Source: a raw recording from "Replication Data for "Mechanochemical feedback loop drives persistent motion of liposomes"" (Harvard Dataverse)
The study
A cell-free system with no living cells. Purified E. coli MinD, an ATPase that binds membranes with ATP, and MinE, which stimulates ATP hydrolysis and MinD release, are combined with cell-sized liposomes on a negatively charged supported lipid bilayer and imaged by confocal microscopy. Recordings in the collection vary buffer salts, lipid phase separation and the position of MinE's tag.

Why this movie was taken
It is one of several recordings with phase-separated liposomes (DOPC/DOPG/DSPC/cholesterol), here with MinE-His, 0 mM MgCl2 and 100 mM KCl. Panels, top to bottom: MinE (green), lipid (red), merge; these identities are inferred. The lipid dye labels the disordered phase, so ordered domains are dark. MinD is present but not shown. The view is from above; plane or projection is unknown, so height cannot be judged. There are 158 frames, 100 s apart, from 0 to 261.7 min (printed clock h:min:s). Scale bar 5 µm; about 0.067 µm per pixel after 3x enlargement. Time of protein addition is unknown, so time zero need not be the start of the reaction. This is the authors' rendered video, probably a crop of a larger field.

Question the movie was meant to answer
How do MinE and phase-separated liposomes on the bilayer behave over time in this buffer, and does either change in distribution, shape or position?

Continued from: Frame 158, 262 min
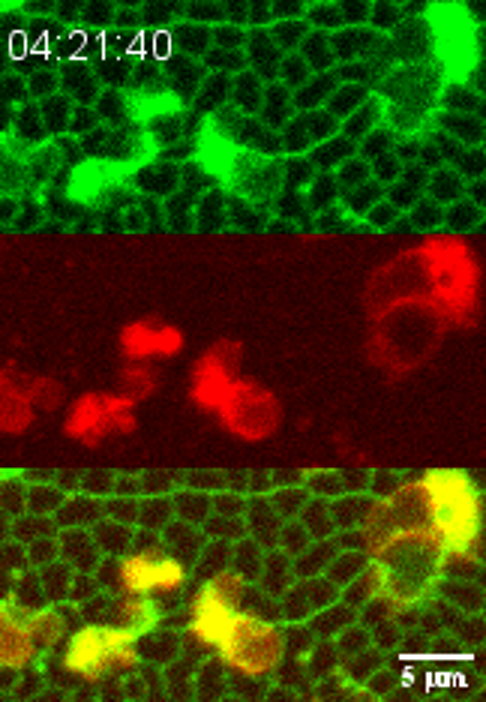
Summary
MinD-ATP docks on charged lipid and recruits MinE, which triggers hydrolysis and MinD release. This cycle, known from other work, probably patterns the membranes here, although MinD is not shown. MinE on the supported bilayer starts nearly uniform with a faint texture, forms a fine mesh by 15 min and a honeycomb by 32 min. The compartments empty of MinE at about 62–70 min and then coarsen abruptly, losing about 40% of their number between 67 and 73 min. Layout adjusts slowly afterwards; from about 125 min the main walls largely hold, and late thin walls divide some compartments again.

Liposomes keep changing over this pattern. A membrane mass appears within 100 s at 7–8 min. One MinE-poor vesicle separates from it at 38–53 min, trailing a MinE-coated strand, moves over 20 µm in all, meets another vesicle at about 122 min, and stays against it, flattening, pivoting and rounding. It is probably the large vesicle seen at the start. The mass forms lobes, an arch and a small vesicle. New liposomes appear at 203–205 min, preceded by an out-of-focus haze, and at 223–225 min. The last 200 s are quiet.

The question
Partly answered. Both components change. MinE reorganises from nearly uniform to a coarse, quasi-stationary honeycomb (0, 67, 73 and 158 min), and liposomes move and change shape (67, 158, 205 and 225 min). The travelling vesicle moves while its neighbours stay put, which excludes whole-field drift. MinE stays strongest on compact, dye-rich membrane but also coats dye-poor strands, so lipid phase alone may not set its distribution.

The movie does not show what causes the motion. Elsewhere MinDE oscillations can spread and tubulate stacked membranes on supported bilayers through adhesion (PMC7986748), so an active cause is plausible, but there is no control lacking MinD, MinE or ATP here, and tethers or passive relaxation could contribute. Unknown height and a focus shift near 218–223 min blur shape and domain changes, and 100 s sampling could hide fast waves.

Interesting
1. A dye thread crosses the bilayer at 135–137 min, and a MinE wall forms along it within about 5 min and lasts to the end; strands likewise persist along the vesicle's path. Deposited membrane may template the pattern, giving the bilayer a memory. The order of events is clear; templating, rather than simple coating of leftover lipid, is moderately likely. Test: bleach or cut the strands, or deposit threads deliberately.

2. The second newcomer's two parts carry different amounts of MinE for their dye from landing to the end, with the ring holding about half as much as the filled part. Bright areas nearly saturate, so the true contrast could be larger. Membrane phase, charge or stacking could set it. Test: image MinD, MinE and an ordered-phase marker in z-stacks, with uniform liposomes as controls.

3. The honeycomb's emptying and coarsening at 62–73 min occur together in other areas of the same run. That points to a shared cause, such as a changing pool of protein or ATP, rather than to local liposomes. The synchrony is clear; its cause is unknown. Test: repeat while varying MinE, MinD or ATP supply, and record the solution signal.

